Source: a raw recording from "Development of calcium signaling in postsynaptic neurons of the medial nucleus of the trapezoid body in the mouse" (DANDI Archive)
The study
The authors image calcium in neurons of the medial nucleus of the trapezoid body (MNTB), an auditory brainstem relay, in slices from mice aged one day to three weeks (hearing starts at about day 12), while giving transmitter receptor agonists or trains of electrical stimuli.

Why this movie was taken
It is one of many recordings made to compare receptor types and ages, and was not chosen for what it shows. The slice is from a male mouse at postnatal day 21. The drug is recorded as DHPG, an agonist of group I metabotropic glutamate receptors, but the file was named NMDA when acquired, so this is uncertain. Application time and dose are not stored. Left: widefield GCaMP fluorescence (brighter when calcium rises), not corrected for bleaching. Right: dF/F against the first 40 s, smoothed and roughly corrected for bleaching; dark grey is no change, black -3.5%, white +10.5%. Motion is not corrected: paired light and dark edges suggest tissue movement, slowly darkening cells may be bleaching, and horizontal bands or uniform shifts may be optical. The 100 frames are every second raw frame, about 6 s apart, from 0 to 594.9 s. Pixels are binned 4x4; spatial scale is not recorded.

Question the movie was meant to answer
Does calcium in MNTB neurons at this age change during agonist application, and if so when and in which cells?

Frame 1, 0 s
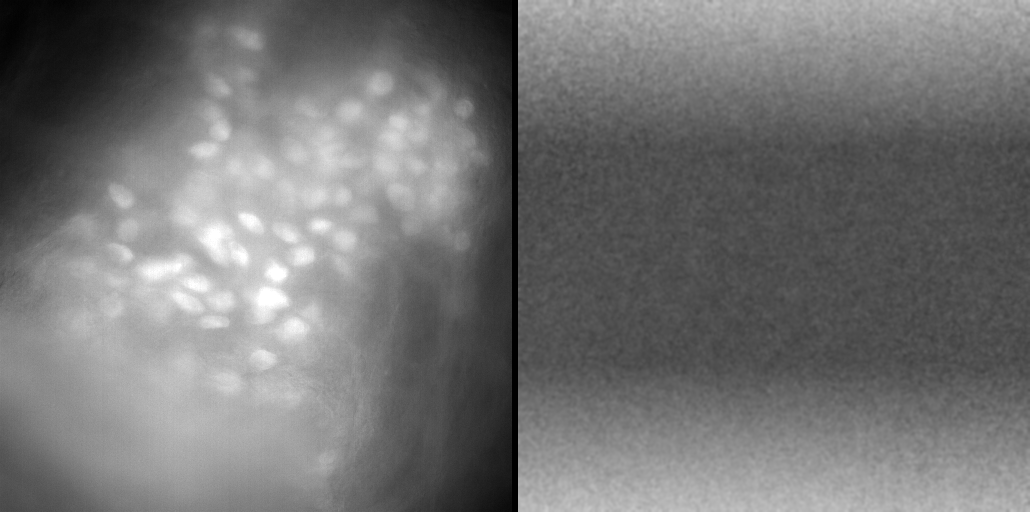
The principal neurons of the MNTB are resting here, before any visible agonist response. Several dozen rounded or oval GCaMP-expressing somata form a loose cluster within diffuse fluorescence, probably from neuropil and out-of-focus cells. Some somata are much brighter than others, but raw brightness mixes indicator expression, depth and resting calcium, so it does not identify the more active cells.

From other work, each principal neuron typically receives one giant glutamatergic terminal, the calyx of Held, and converts that fast, reliable excitation into glycinergic inhibition of other auditory brainstem nuclei. By P21, about nine days after hearing onset, AMPA receptors carry most of the fast transmission, while NMDA receptor currents have usually declined.

The agonist tests which calcium routes remain. DHPG would act through group I mGluRs, Gq and phospholipase C to release calcium from IP3-sensitive stores, possibly with added membrane entry; NMDA would admit calcium directly through its receptor channels. Because the drug's identity is uncertain, timing alone will not settle the route.

In dF/F no soma stands out from the noise. The raised bands cross cell-rich and cell-poor tissue alike, so they are probably optical rather than a calcium rise.

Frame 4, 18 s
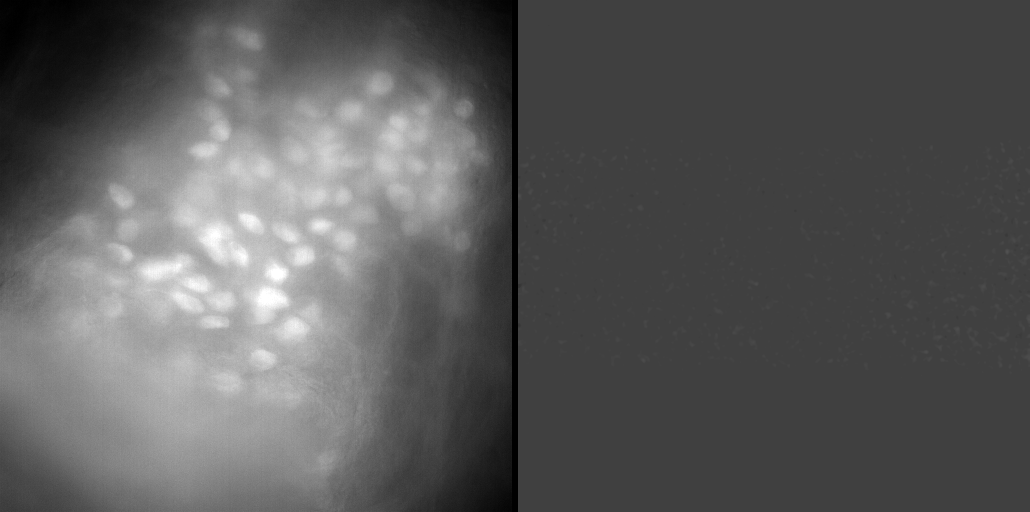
The principal neurons stay at rest: over these 18 s no soma brightens or dims against its neighbours, and the cells hold their positions. This gives no sign of an agonist response yet. In slices the calyx axons are usually cut off from their parent cells in the cochlear nucleus, so quiet somata are expected, with calcium probably held low by pumps, exchangers and buffers. A short spike burst could still rise and decay unseen between samples 6 s apart.

The bands fade together across cell-rich and cell-poor tissue, which strengthens the optical reading. The almost featureless dF/F at 18 s should not be taken as extra-quiet cells. This moment lies inside the 40 s reference period and probably nearly coincides with the reference value itself, for example if that is a median, so its flatness comes from the calculation. The raw somata are the better evidence for rest here.

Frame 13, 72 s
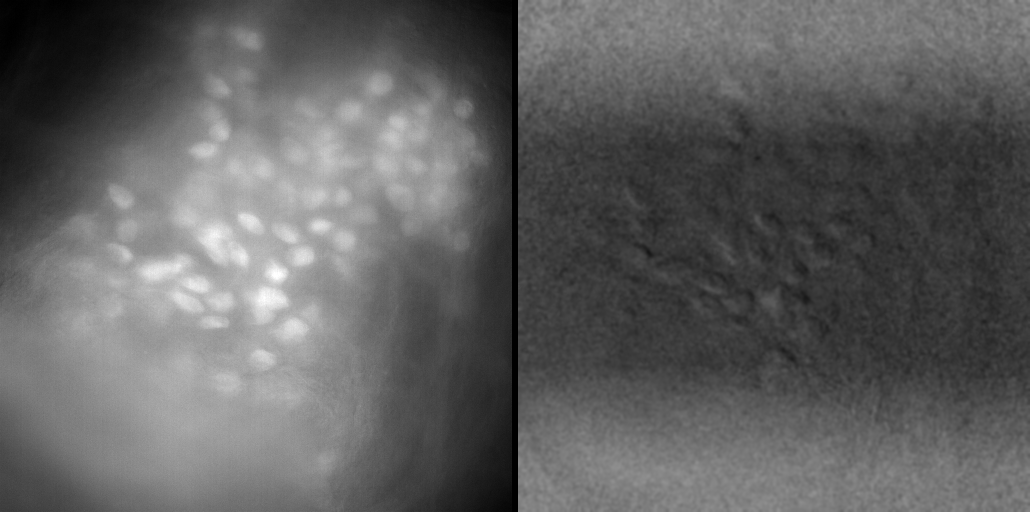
The MNTB still shows no population-wide calcium response, but one spot behaves differently. Beside the brightest soma of the lower central group, a compact patch lights up between 48 and 54 s, then weakens but persists to 72 s. Its sudden onset and partial fade differ from the cell outlines, which sharpen steadily, so it may be a small calcium rise in that neuron or an out-of-focus neighbour. However, it sits on the flank of a very bright cell, where a slight shift could mimic a rise.

From about 48 s most other somata show paired light and dark edges rather than filled brightening, so the tissue is creeping by a fraction of a cell width. Changing bath flow could cause this, as could slow relaxation of the slice, so it does not date the drug's arrival. The outer bands reverse sign within seconds across cell-rich and cell-poor tissue, again pointing to optics.

One doubtful cell cannot distinguish agonist action from spontaneous activity; a drug response should recruit more neurons.

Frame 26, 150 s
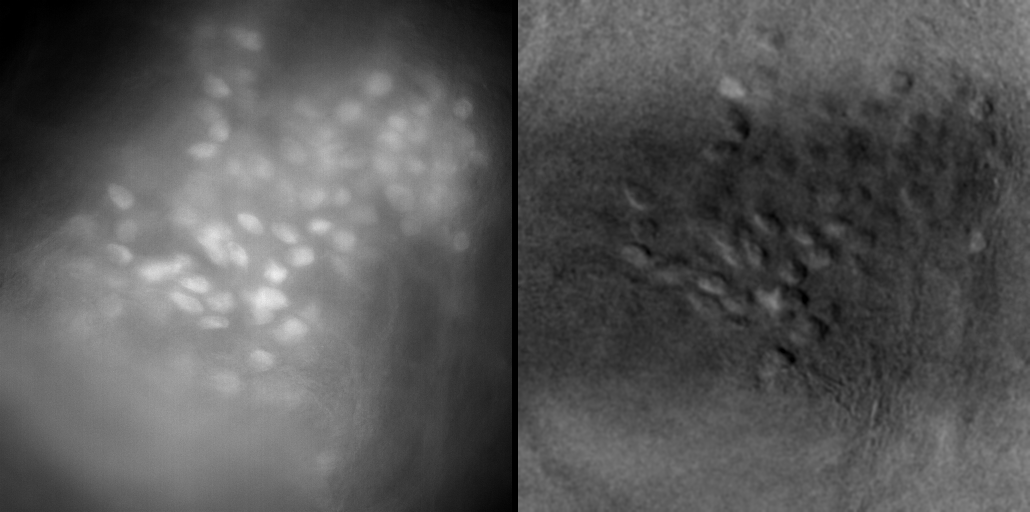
The MNTB principal neurons show no clear shared calcium response through 138 s, but a few somata may be starting one at 150 s. Between 138 and 150 s, a small soma at the edge of the dense cell group brightens as a filled spot, and several central somata gain light interiors. That abruptness suits calcium entry or store release better than slow creep. However, nearby cell-poor tissue lightens too, so a focus or illumination change remains possible.

Before this, the cells' paired edges deepen gradually, and fibre-like texture outside the cluster develops the same light-dark lines, so the whole slice is probably still creeping. One soma in the upper strand brightens slowly from about 84 s, perhaps by moving into focus. Many somata in the dense group darken, which fits bleaching or defocus better than falling calcium.

The patch beside the brightest soma persists and strengthens alongside these edges, which weakens my earlier suggestion of a brief calcium rise there.

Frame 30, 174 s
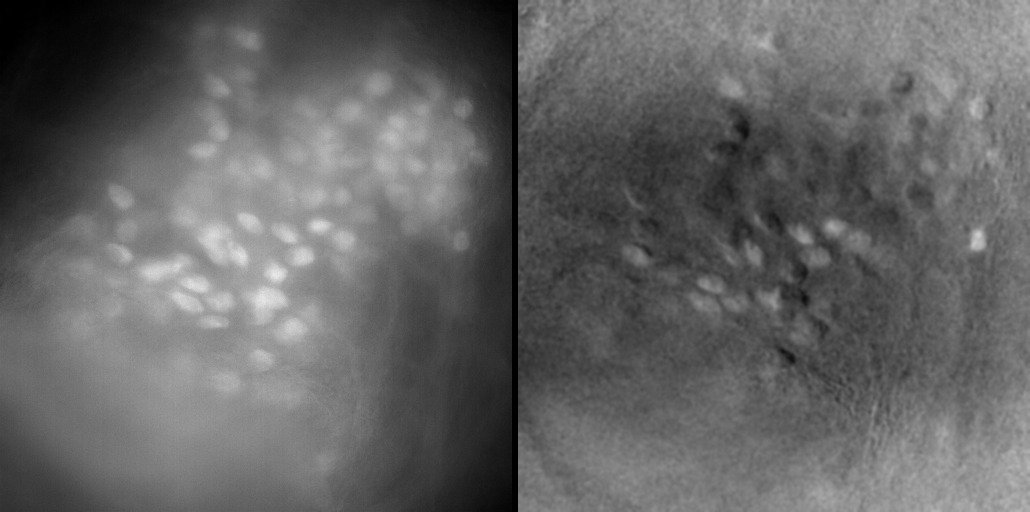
A subset of MNTB neurons now shows a probable calcium response, strengthening the tentative onset at 150 s. The small soma at the edge of the dense group fills sharply by 156 s, then stays bright through 174 s. Several central somata also fill from 156 s, a neighbour joins by 168-174 s, and two other edge cells brighten by 162 s. This staggered, cell-by-cell filling is hard to explain by tissue creep or illumination alone, though paired edges persist and the surrounding tissue also lightens, perhaps from neuropil or out-of-focus cells.

Agonist arrival is the likely cause. The held signal suggests that calcium entry or store release is roughly balancing clearance, which fits either drug. Uneven recruitment could reflect drug penetration, receptor number or indicator level; several dense-group somata remain dark.

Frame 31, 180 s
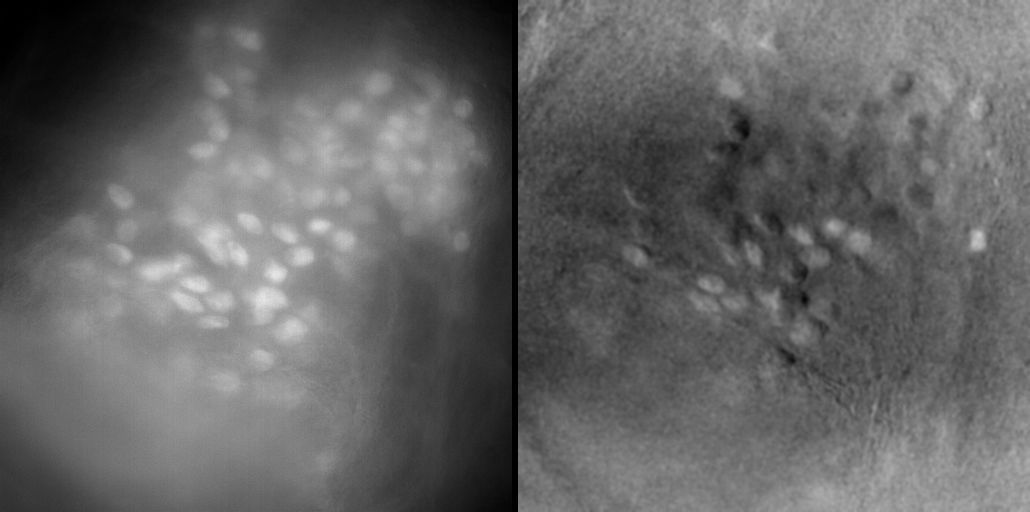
The calcium response is still recruiting MNTB neurons one at a time. The neuron that began to fill at 168-174 s, at the end of the central row, brightens clearly by 180 s and now matches its earlier-responding neighbour. No other central soma makes a comparable gain in these 6 s. The paired edges and fibre texture barely change, so fresh tissue movement is an unlikely cause.

The small edge cell and the earlier central responders stay high, so calcium in them is probably still being supplied about as fast as it is cleared. The other two edge cells look fainter, which could mean early recovery, but the change is small and the surrounding tissue is uneven.

Delays of tens of seconds between neighbours probably reflect local drug access or different thresholds for store release or calcium entry; they do not identify the receptor. Several dense-group somata remain dark, with no visible calcium rise.

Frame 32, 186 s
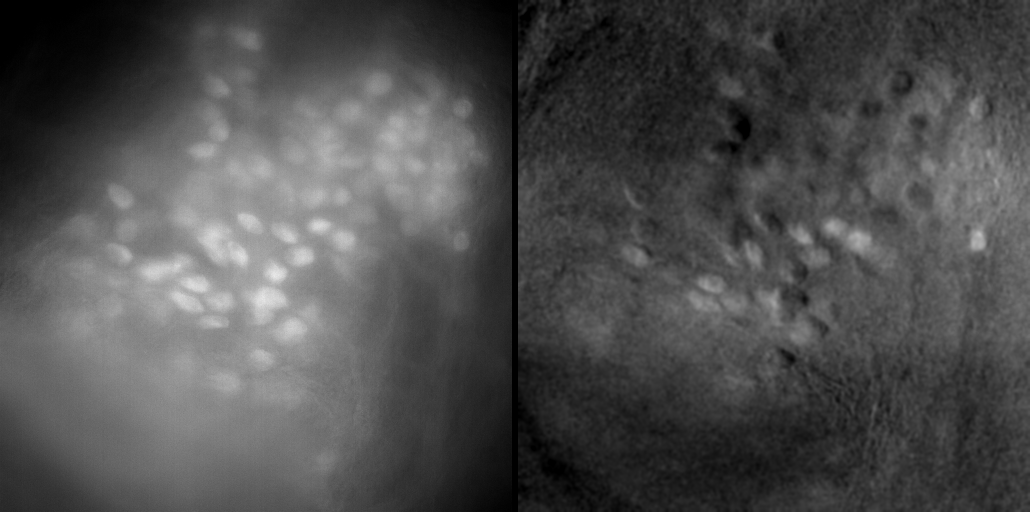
The responding MNTB neurons hold their raised calcium through this interval, with no clear new recruitment. The small edge cell and the central responders stay bright, and the neuron at the end of the central row remains at least as bright as its neighbour. Calcium supply, through entry or store release, is probably still keeping pace with pumps and exchangers, although the indicator's own slow decay could hide a small decline.

The tissue above and below the cluster darkens within 6 s while the middle lightens, across cell-rich and cell-poor areas alike. This is the optical banding again, and the somata keep their contrast through it, which supports a calcium signal in the cells themselves. It also makes neuropil calcium a poor explanation for the broad lightening I noted at 174 s.

Several dense-group somata remain dark or dark-rimmed. Against this shifting background, the possible early recovery of the other two edge cells remains unproven.

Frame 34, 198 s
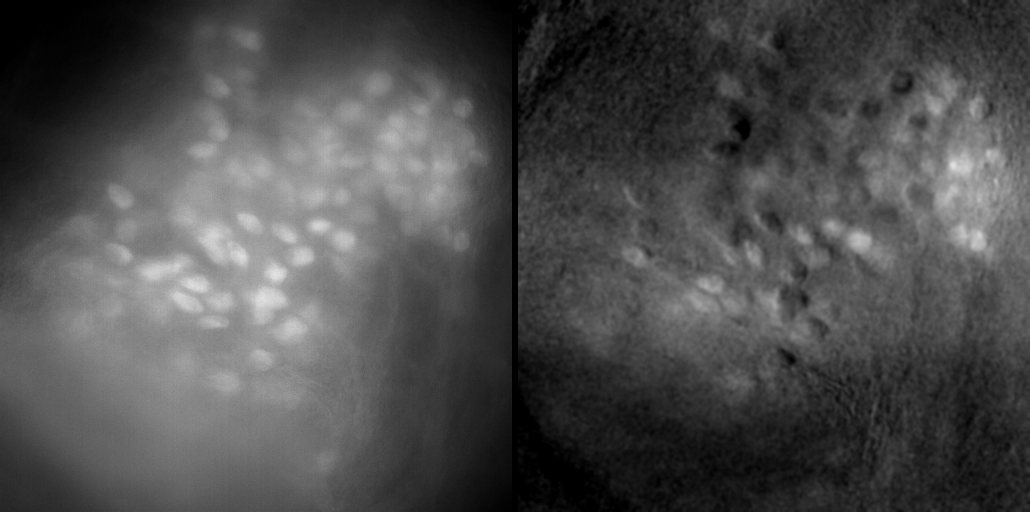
The calcium response now spreads into the outer half of the dense group of MNTB neurons, the first recruitment of many neighbours together. A patch there begins to glow by 192 s, and by 198 s several filled somata stand out within it, while a new soma fills directly beside the small edge cell that responded first. The glow between them is probably out-of-focus neurons and neuropil. It is confined to this cell-rich patch and keeps growing as the optical bands reverse, so my doubt about neuropil calcium at 186 s should not extend to it.

Synchrony within the patch suggests that the agonist reached an effective level there together, or that the cells share a threshold. A single advancing drug front fits poorly, because central neurons responded earlier and inner dense-group somata remain dark. The neuron at the end of the central row stays high while its neighbour fades somewhat, perhaps because clearance has begun to outpace supply there.

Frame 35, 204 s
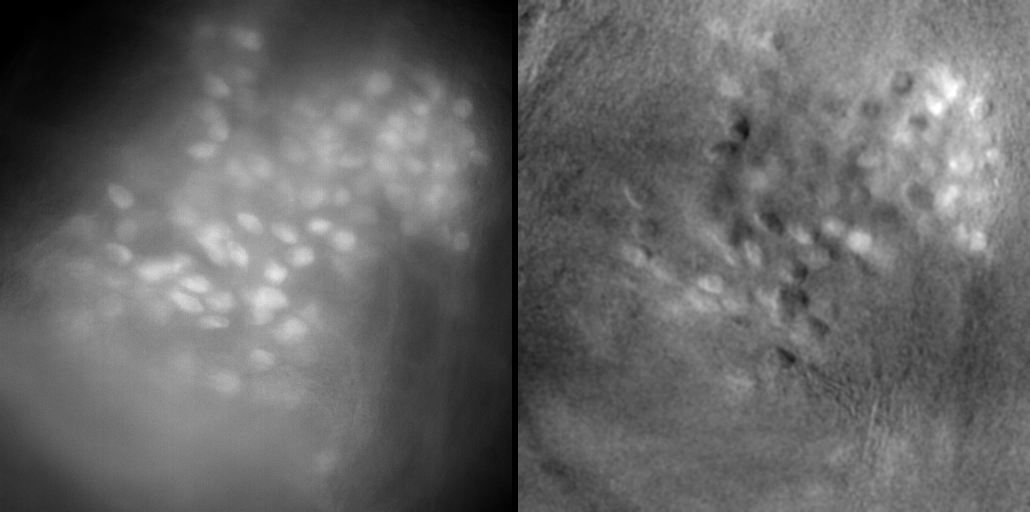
The calcium response extends along the outer dense group, recruiting MNTB neurons at the end farthest from the small edge cell that responded first. Two neighbouring somata there, only faintly raised at 198 s, become among the brightest in the field by 204 s, and a third at the margin and one farther inward also strengthen. The optical band has lightened this end of the slice, but these somata gain more than the tissue around them, so calcium is probably rising in the cells.

Recruitment within this patch now looks sequential, which could reflect gradual drug access or differing thresholds. Dark somata remain directly beside bright ones, so local access alone is a weak explanation; receptor number, store filling or indicator level may differ between neighbours.

The earlier patch neurons and the neuron ending the central row stay high. The glow between the patch cells weakens as the band moves off, so part of what I called neuropil or out-of-focus calcium at 198 s was probably optical.

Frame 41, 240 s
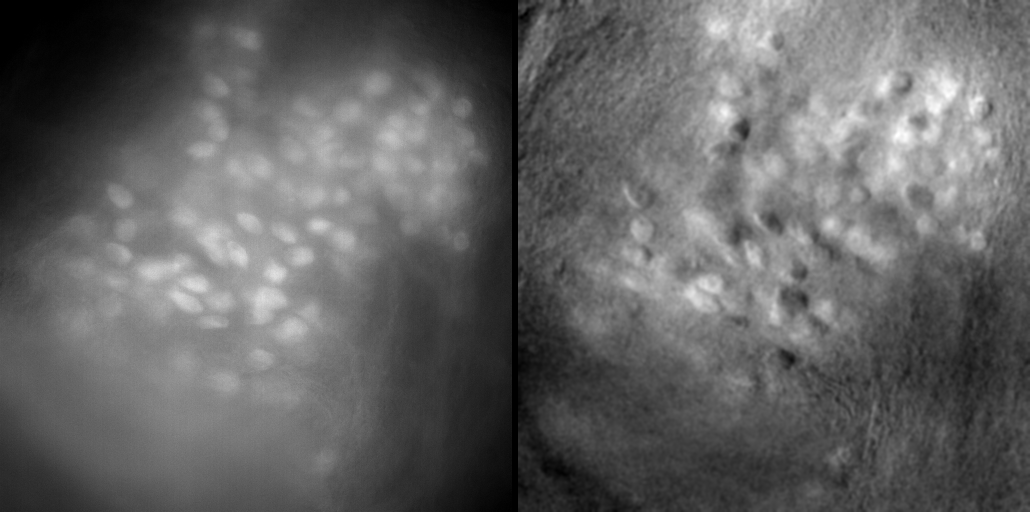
The calcium response now reaches much of the MNTB, including inner dense-group neurons that had looked unresponsive. From about 222 s several of these somata fill and the tissue between them glows, probably from out-of-focus cells and neuropil. A soma in the upper strand fills by 234-240 s, as does one below the central group, and one on the far side of the cluster fills gradually. The optical bands still shift, but they cannot account for separate somata filling at different times. Many of the dark cells I noted earlier were therefore late responders, although several others stay dark.

The neuron ending the central row behaves oppositely: it has passed its peak, reached at about 200 s, and loses roughly half of its rise by 240 s, step by step rather than all at once. The brightening tissue around it hides much of this decline. Clearance has probably begun to overtake supply there, through receptor desensitisation, store depletion or waning firing. Each neuron thus seems to follow its own time course. Dense-group recruitment runs roughly from outer to inner, so gradual drug access may contribute, but scattered responders elsewhere also suggest differing thresholds.

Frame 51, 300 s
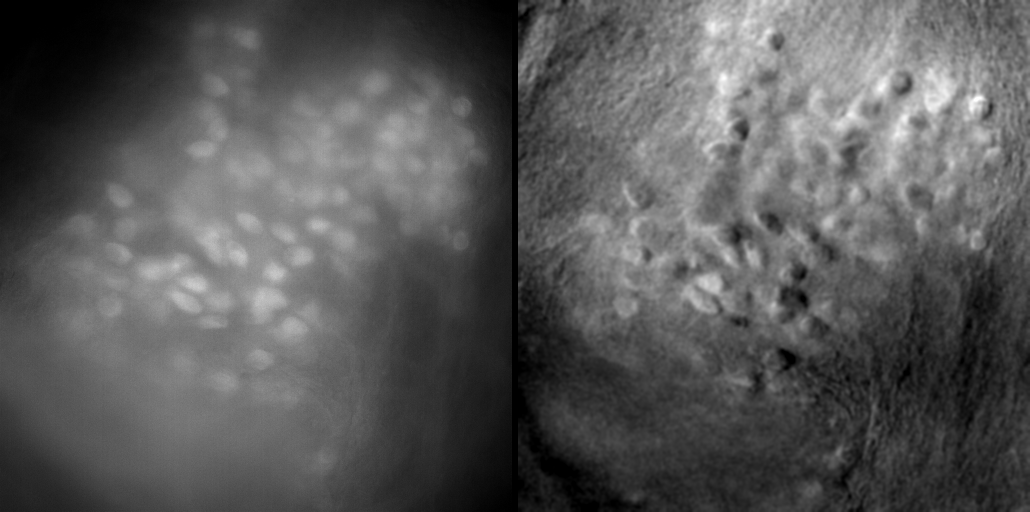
Recovery now dominates the MNTB calcium response: many neurons that filled between 198 and 240 s are declining, while a few others are recruited late. The recently filled upper-strand soma begins to fade at about 246-252 s and has lost most of its rise by 282 s. The dense group loses filled interiors and intervening glow unevenly, with some inner somata darkening by 258 s, while a few cells at its outer margin remain raised. Pumps and exchangers are probably outpacing calcium supply in most responders, through drug washout, receptor desensitisation, store depletion or waning firing.

Some neurons run against this trend. The upper cell of the central pair keeps gaining until about 264-270 s and is still well raised at 300 s, while its partner eases slowly. An inner dense-group soma fills between about 246 and 264 s. On the far side of the cluster, a soma fades to an outline as a neighbour below it fills from about 270 s and stays raised to 300 s. These opposite changes in nearby cells argue against uniform bleaching or illumination change. Paired edges persist, so darkness below baseline probably reflects movement, defocus or imperfect bleaching correction, rather than calcium falling below rest.

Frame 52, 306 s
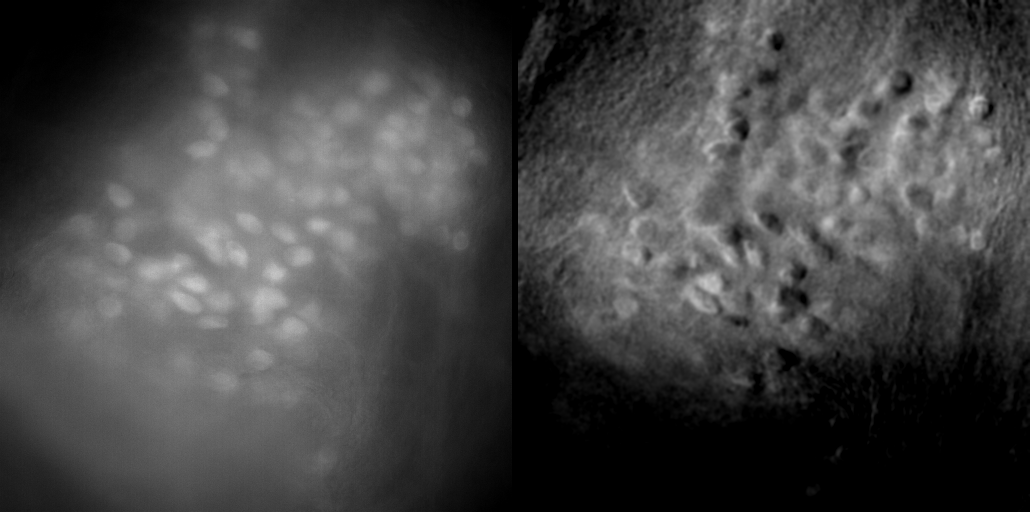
The MNTB neurons change little over these 6 s: mixed recovery continues, with no clear new recruitment. The central pair keep their raised calcium, still standing out from their neighbours, so supply in these two cells is probably still close to clearance. The late responder on the far side of the cluster also stays visible, though fainter along with the tissue around it.

The tissue above and below the cluster darkens abruptly, including cell-poor regions and fibre texture, while the middle changes much less. This is the optical banding again, so it should not be read as a sudden, shared fall in calcium. A few cells at the outer margin of the dense group look less bright, but the tissue beside them dims too; further recovery there is possible but unproven.

The dark somata keep the same paired edges, so the slice has probably not shifted much.

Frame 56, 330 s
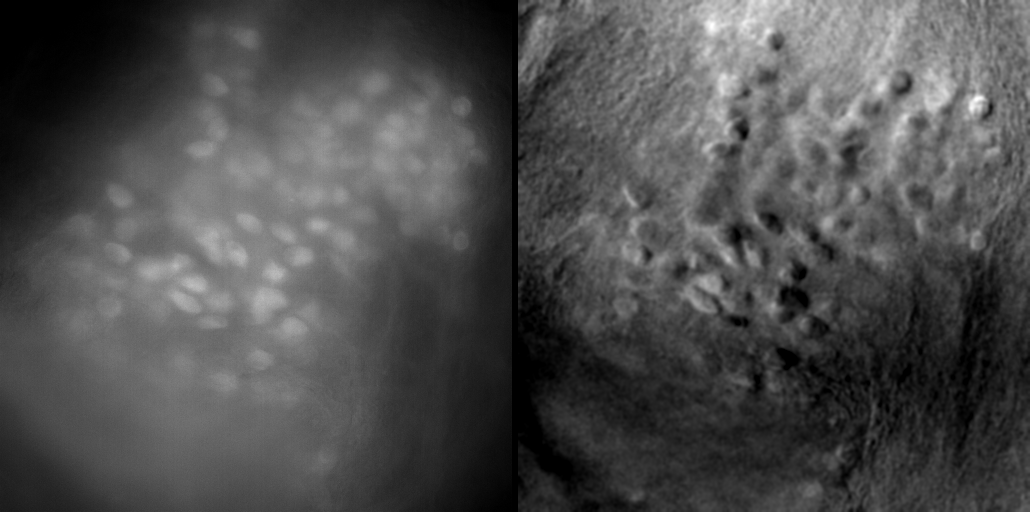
The MNTB neurons continue a slow, partial recovery over these 24 s, with one possible exception. The upper cell of the central pair loses only a little of its rise and its partner hardly changes, although both look more like outlines as the slice creeps. Clearance probably exceeds calcium supply only slightly in them. The late responder on the far side of the cluster fades toward its surroundings. A round soma at the outer margin of the dense group, which rose only slightly when its neighbours responded, now brightens slowly while nearly every other cell holds or falls. A late, isolated calcium rise is possible, but the change is still small and the cell's dark flank shows that movement contributes.

The cell-poor tissue above and below the cluster lightens within 6 s of 306 s and then changes little. This reversal confirms that its earlier darkening was optical. An upper-strand patch brightens with it, so I would not count that as a late response. The dark somata keep their paired edges, leaving their calcium level uncertain.

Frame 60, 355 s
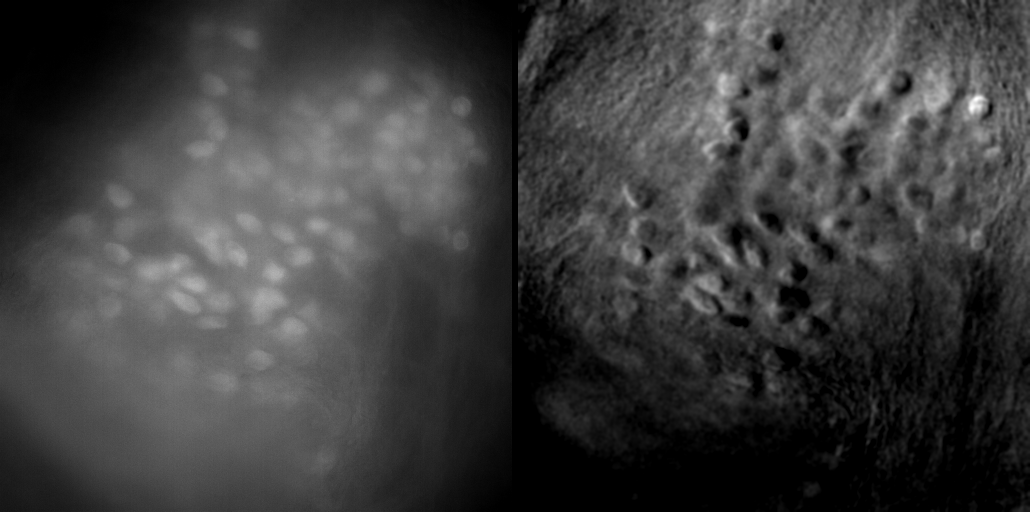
The MNTB neurons continue to recover one by one, while one cell at the outer margin of the dense group does the opposite. An inner dense-group soma that still looked raised at 330-337 s loses its filled brightness over the next 18 s and ends as a dark-edged outline, while neighbouring cells change much less. Its calcium is probably falling as pumps and exchangers outpace a waning supply. The small edge cell, among the first to respond, now looks like a ring, but it keeps about half of its peak rise and declines only slowly. The central pair look like outlines mainly because the slice is moving; they too have lost little.

The round soma at the outer margin about doubles its small rise over these 25 s, to roughly 2% above its surroundings. No other soma gains comparably and its neighbours along the same margin do not brighten, so a general focus change is a poor explanation. A late calcium rise confined to this cell is likely, through spontaneous firing, continued entry or slow store release, although movement adds to its light side.

The abrupt darkening of cell-poor tissue below the cluster at 349 s, then above it by 355 s, is optical banding again, not a shared fall in calcium.

